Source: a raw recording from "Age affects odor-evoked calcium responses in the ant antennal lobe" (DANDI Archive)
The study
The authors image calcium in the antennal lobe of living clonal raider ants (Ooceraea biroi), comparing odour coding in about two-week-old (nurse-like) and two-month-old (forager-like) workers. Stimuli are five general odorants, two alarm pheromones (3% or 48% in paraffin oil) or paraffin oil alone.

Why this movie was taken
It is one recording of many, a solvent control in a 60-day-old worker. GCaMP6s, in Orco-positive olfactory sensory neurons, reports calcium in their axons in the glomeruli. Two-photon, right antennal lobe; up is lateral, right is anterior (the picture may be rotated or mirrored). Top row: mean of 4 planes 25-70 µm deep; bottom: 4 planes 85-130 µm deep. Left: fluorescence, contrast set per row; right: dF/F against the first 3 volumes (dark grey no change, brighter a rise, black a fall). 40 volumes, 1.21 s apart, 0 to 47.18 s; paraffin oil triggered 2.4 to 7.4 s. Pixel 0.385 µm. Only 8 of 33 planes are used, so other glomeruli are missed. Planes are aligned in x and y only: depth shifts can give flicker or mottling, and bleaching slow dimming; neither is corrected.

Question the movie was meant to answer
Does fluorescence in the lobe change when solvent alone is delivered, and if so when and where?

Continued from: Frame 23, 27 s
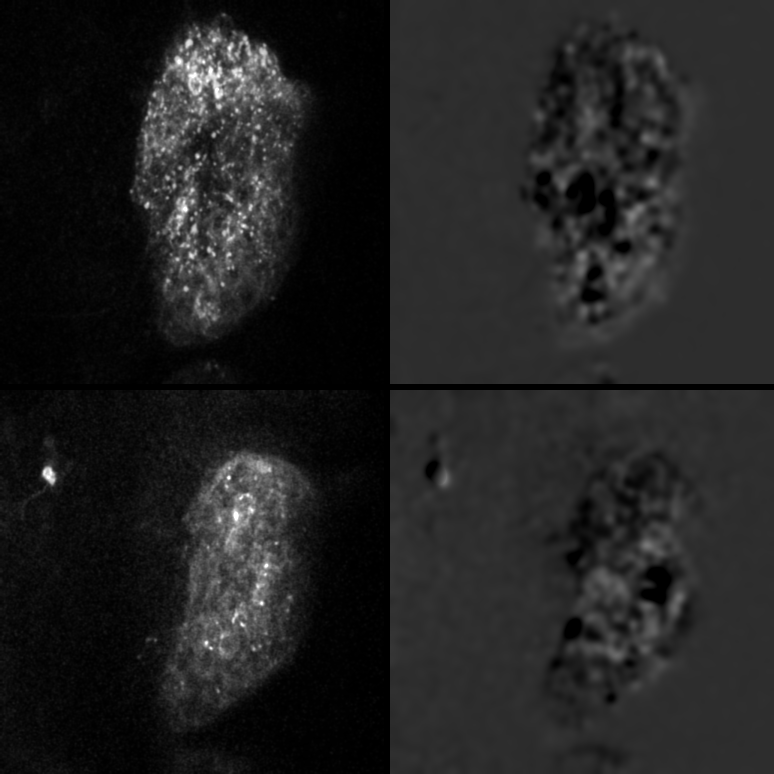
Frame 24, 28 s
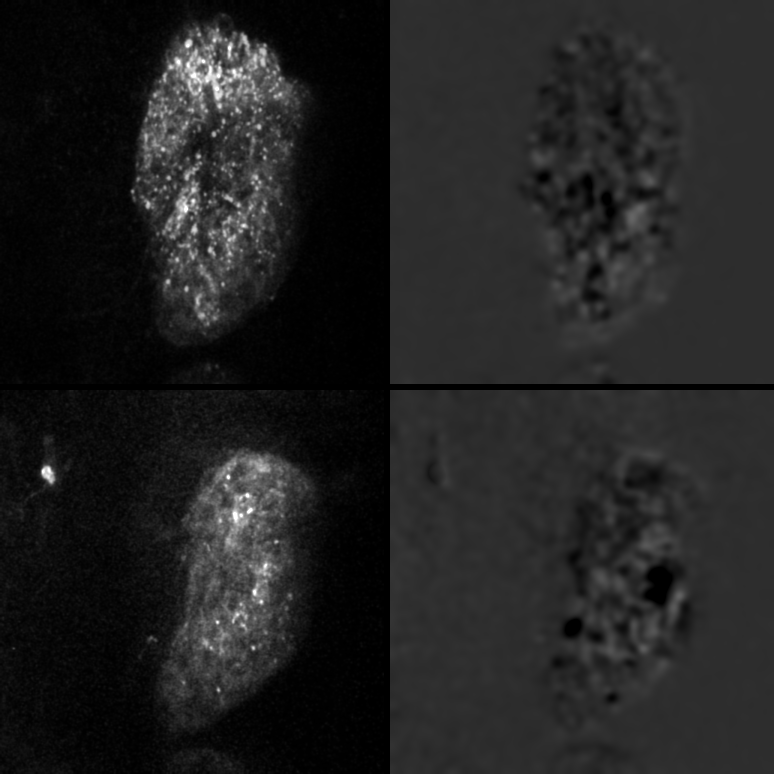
The sensory axons still show no convincing recruited glomerulus about 20 s after the solvent trigger ended; the shallower lobe has probably moved partway back toward its baseline depth. Its deep central falls shrink and most surrounding rises fade together, while the elongated structure near the centre becomes visible again. This matches the recovery at 25 s and again argues against inhibition, since separate axon groups would have to recover in one volume along with their anatomy. The compact anterior-medial rise seen at 25 and 27 s survives almost unchanged, near 23%, while its lateral neighbour halves. It could be local calcium entry, but it must persist while the anatomy is steady.

In the deeper lobe the anterior cluster, the posterior-edge spot and the medial-posterior site stay low, although the broad medial rise breaks up and the cell-like body's paired fall and rise nearly vanishes. This uneven return resembles 19 s and suggests displacement varies across the tissue; lasting low firing in the cluster and medial-posterior site is less likely but not excluded.

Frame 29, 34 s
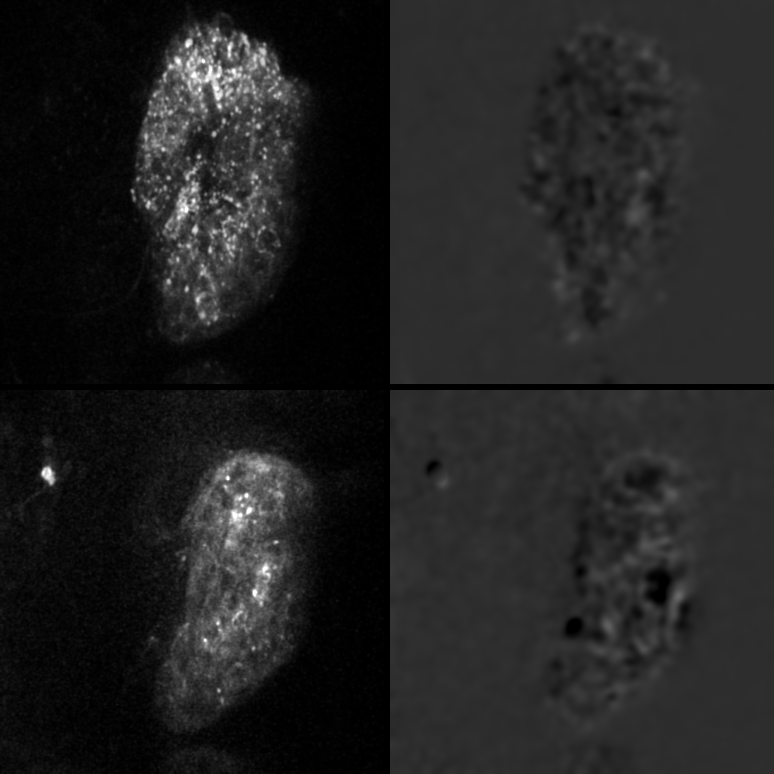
The sensory axons still show no convincing recruited glomerulus about 26 s after the solvent trigger ended. In the shallower lobe, the central and medial-tip falls deepen until 30 s, ease, then largely clear between 33 and 34 s as ring-like outlines sharpen again anterior-medially and near the medial tip. Recovery of so many terminals together with their anatomy again fits tissue returning toward its baseline depth. The mild, diffuse dimming left behind could include bleaching.

The compact anterior-medial rise lasts through 33 s, long enough for a slow calcium transient, but it strengthens at 30 to 31 s with the falls and weakens to about 16% as they clear. That shared timing favours displacement, although the remnant leaves local calcium entry possible.

The deeper lobe again recovers less: the anterior cluster and the medial-posterior site stay low, though the anterior fall shrinks and the posterior-edge spot returns from about 20% below baseline to within 10% by 34 s. A dark-centred ring near the lateral end becomes clearer, resembling the 25 s pattern, so it more likely reflects a repeated tissue position than selective inhibition.

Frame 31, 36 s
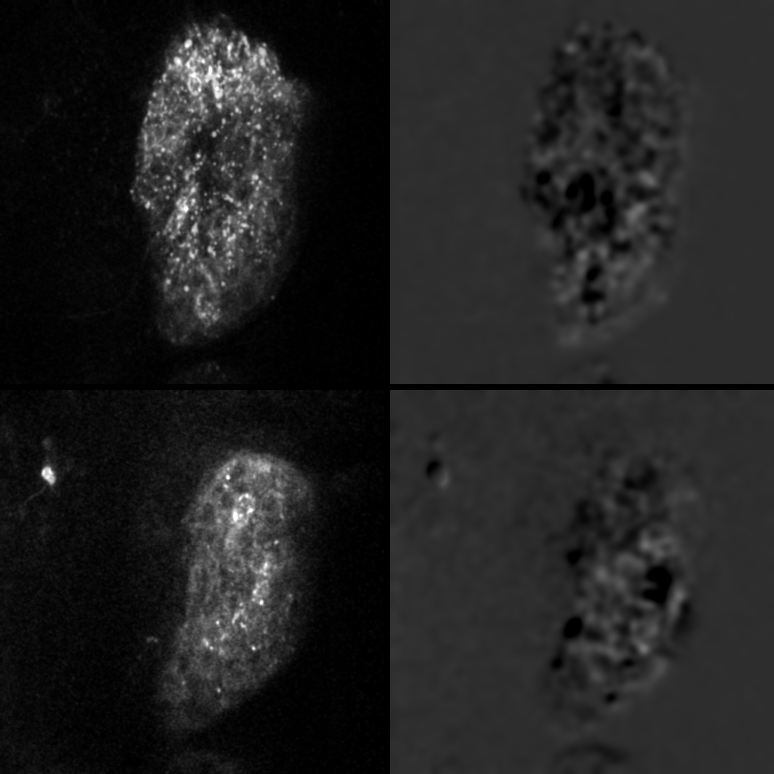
The sensory axons still show no convincing recruited glomerulus about 29 s after the solvent trigger ended; the lobe has probably begun another depth excursion. In the shallower lobe, central and medial-tip falls return at 35 s and deepen at 36 s, while the elongated central structure breaks into separate spots and the anterior-medial ring is lost. This resembles the 24 and 27 s states, so labelled axons leaving the sampled depths explain the falls better than late inhibition. The compact anterior-medial rise dips to about 11% at 35 s, then doubles at 36 s, changing shape and gaining small neighbouring rises as the falls deepen. That weakens, without excluding, local calcium entry.

The deeper lobe moves too: a bright lateral cluster resolves into a ring-like outline, and the dark-centred dF/F ring near the lateral end breaks up as a patchy medial rise strengthens. The posterior-edge spot drops again to about 20% below baseline. The anterior cluster and the medial-posterior site stay low, so their baseline structures probably remain displaced; bleaching alone would not produce these mixed changes.

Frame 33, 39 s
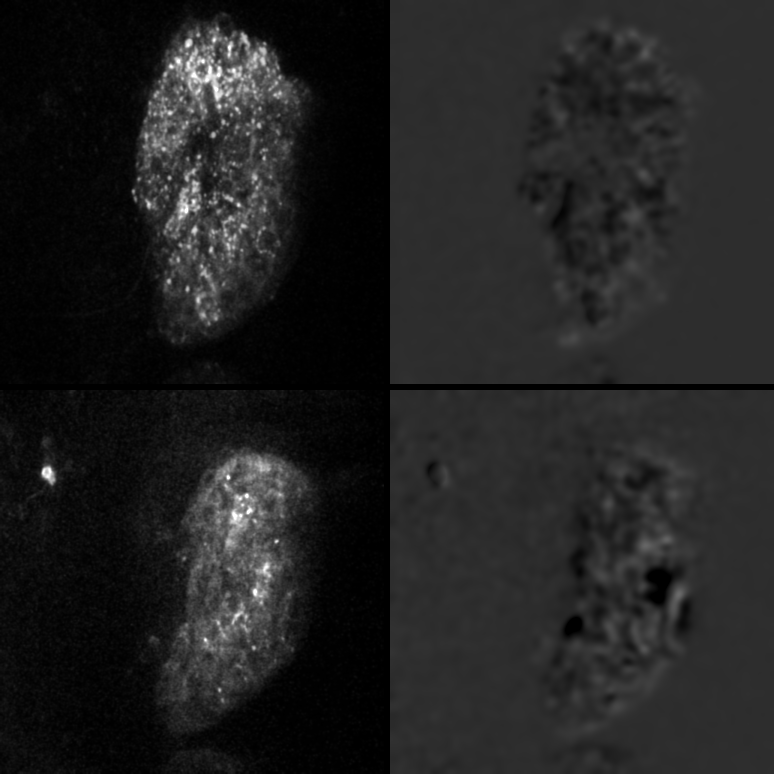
The sensory axons still show no convincing recruited glomerulus about 31 s after the solvent trigger ended; the excursion that began at 35 s is reversing. In the shallower lobe, the deep central and medial-tip falls shrink at 38 s and largely clear by 39 s, as the elongated central structure becomes continuous again and ring-like outlines return anterior-medially. A thin fall now runs along that structure's posterior side, as a slightly offset axon bundle would produce. The compact anterior-medial rise fades with them to about half its 36 s size, further weakening local calcium entry as its cause. Mild diffuse dimming remains and could include bleaching.

The deeper lobe again returns only partly. The medial rise and the cell-like body's signal weaken, the lateral cluster's ring breaks into spots by 39 s, and the posterior-edge spot recovers to about 10% below baseline, but the anterior cluster and the medial-posterior site stay low. Their baseline structures probably remain displaced, although lasting low calcium there cannot be excluded.

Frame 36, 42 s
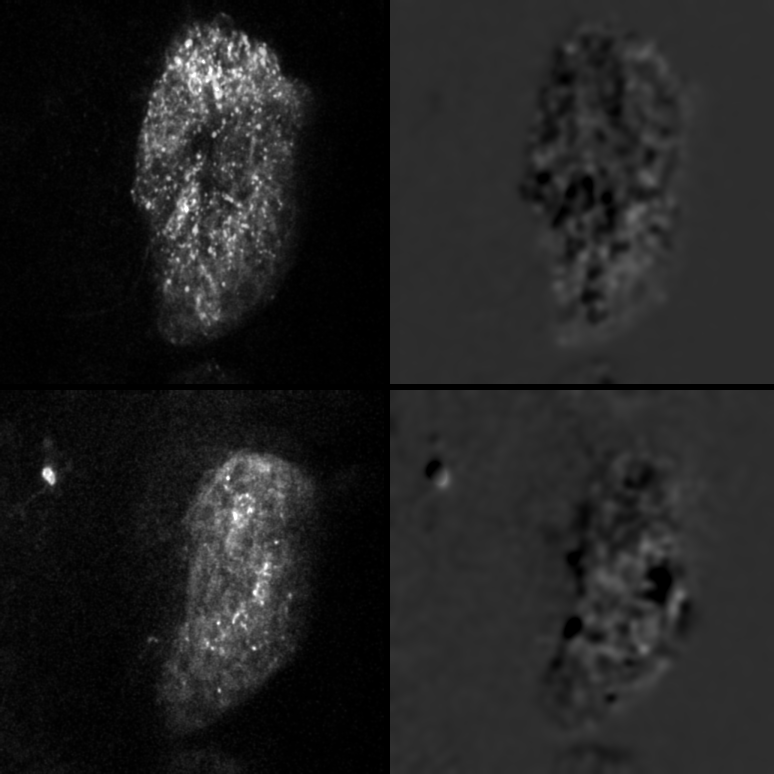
The sensory axons still show no convincing recruited glomerulus about 35 s after the solvent trigger ended; after settling near its baseline depth, the lobe has probably been displaced again. In the shallower lobe, most falls are mild at 40 to 41 s while the anterior-medial ring is visible. By 42 s that ring is lost, deep central falls return and a broad, patchy rise spreads anterior-medially. The compact anterior-medial rise, nearly gone at 40 to 41 s, returns to about 22% in this step, so it tracks tissue position and is probably not local calcium entry.

In the deeper lobe, the anterior cluster brightens and its fall shrinks at 41 s, as the cell-like body's paired signal disappears. Both falls return by 42 s with the medial rise, which weakens lasting low calcium in the cluster. The posterior-edge spot behaves alike, reaching near baseline at 40 to 41 s and dropping more than 20% below it at 42 s, so this margin is moving too. The medial-posterior site stays low throughout, so reduced calcium there remains possible.

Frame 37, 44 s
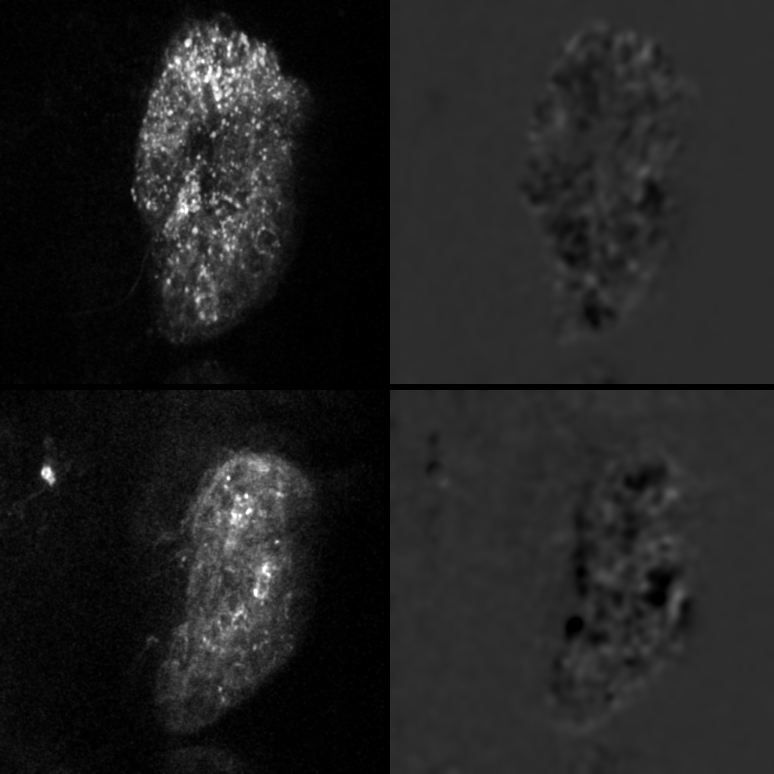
The sensory axons still show no convincing recruited glomerulus about 36 s after the solvent trigger ended; the lobe has probably moved back from the 42 s displacement within one volume. In the shallower lobe, the deep central falls shrink and the anterior-medial rise fades as the ring-like outline there reappears. The compact anterior-medial rise drops from about 22% to baseline in this step, and a fall now lies close to its place. Calcium-loaded terminals would be expected to fade more gradually, so this further supports displacement. The fall at the medial tip has instead become more compact, so the return is not uniform.

In the deeper lobe, the medial rise weakens, the cell-like body's paired signal shrinks to less than half and the anterior cluster takes on a ring-like outline, though still low. The posterior-edge spot recovers from more than 20% below baseline to within 10% of it, as expected of a moving margin. The medial-posterior site stays low, so reduced calcium there remains possible.

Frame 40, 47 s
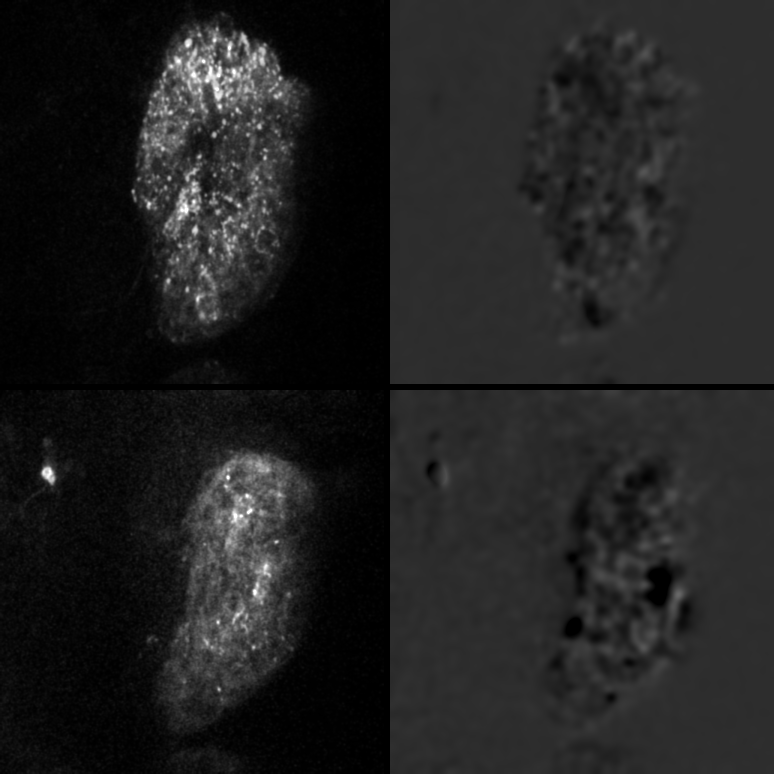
The sensory axons end the recording without a convincing recruited glomerulus, about 40 s after the solvent trigger ended. In the shallower lobe, another brief displacement probably occurs at 45 s: central falls return with two compact anterior-medial rises. The more medial one, at the site that has repeatedly brightened, eases from about 21% to 14% over the next two volumes, a pace compatible with calcium clearing from terminals, but the falls shrink over the same volumes, so shared movement is likelier. The medial-tip fall remains.

The deeper lobe is displaced again as the shallower one recovers. The anterior cluster's fall deepens, a ring-like rise forms medial to it, the posterior-edge spot drops about 20% below baseline, and the cell-like body's paired fall and rise strengthens. The medial-posterior site stays low as it has since 17 s, so reduced calcium there is not excluded.

Fluorescence therefore changes repeatedly, even before delivery, but no change is clearly tied to the solvent. Small responses hidden by movement, or in unsampled glomeruli, remain possible.

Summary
Olfactory sensory neurons in the antenna send axons to the antennal lobe; in insects generally, axons sharing a receptor converge on one glomerulus. An odorant that opens receptor-Orco channels should therefore load those terminals with calcium and brighten GCaMP6s as a compact patch for several volumes. This ant's own 3-hexanone trial shows such a response: several glomerulus-sized patches rise by 6 s, exceed 90% and stay above 60% for over 20 s. No patch convincingly did so with solvent. Central falls, an anterior-medial rise and a fall at the deeper anterior cluster were present at 1 s, before delivery.

During delivery (2.4 to 7.4 s) mixed changes appeared, with the shallower mottling strongest at 6 s. From 12 s the shallower lobe repeatedly returned to a pattern like that at 1 s, notably around 12, 17, 24, 27 to 30, 36, 42 and 45 s, often easing within one or two volumes as the anatomy returned. In the deeper lobe the posterior-edge spot rose and fell with these shifts. The anterior cluster stayed low after 17 s apart from partial recoveries near 21 to 22 and 41 s, and a separate medial-posterior site stayed low to the end. Depth displacement, including slow drift, explains most of this; mean lobe fluorescence stayed within about 5% of baseline, so bleaching is probably minor.

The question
Fluorescence changes, but not in a way that can be tied to the solvent, so the movie answers partly. Variation precedes delivery (1 s). The 4 to 8 s volumes contain a faint medial rise, a posterior-edge spot (20 to 25% at 6 to 7 s) and accompanying falls in the deeper lobe; that spot recurs at 11 and 15 to 16 s, each time with the same anatomy, and drops below baseline within one volume. The largest changes come later, for example at 24, 27 and 36 s. Two later candidates last longer: a compact anterior-medial rise in the shallower lobe, recurring from 12 s after an appearance at 1 s, and a rise lateral to the deeper anterior cluster from 17 s that weakens but never fully clears before the last volumes. Both strengthen and weaken with tissue position. This argues against a strong, sustained response in the sampled glomeruli. It cannot exclude small responses, lasting low calcium at the medial-posterior site, or responses in the unsampled planes.

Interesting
1. The lobe repeatedly returns to similar states (12 with 17 s; 24 with 30, 36 and 42 s), while the 6, 11 and 16 s volumes lie on the opposite side of baseline in the shallower lobe, and the two depths are sometimes out of step. Muscle, gut or haemolymph movements might deform it unevenly. I am fairly confident of displacement, but not of its cause. Faster volumetric imaging with three-dimensional registration, a calcium-independent fluorophore and video of the ant would test this.

2. A bright body with a thin process lies outside the deeper lobe, although olfactory sensory neuron somata sit in the antenna. It could be a central neuron or glial cell expressing the indicator, or an autofluorescent structure. Its identity is uncertain; nuclear, neuronal and glial staining with anti-GFP, and imaging of ants without GCaMP, would separate these.

3. Ring-like outlines recur at both depths, for example anterior-medially in the shallower lobe and in the deeper lateral cluster at 12 and 36 s. They may be axon terminals concentrated around glomerular rims, though swollen axons or other labelled structures could look similar. This is a tentative reading; high-resolution stacks with synaptic and glial stains would test it.

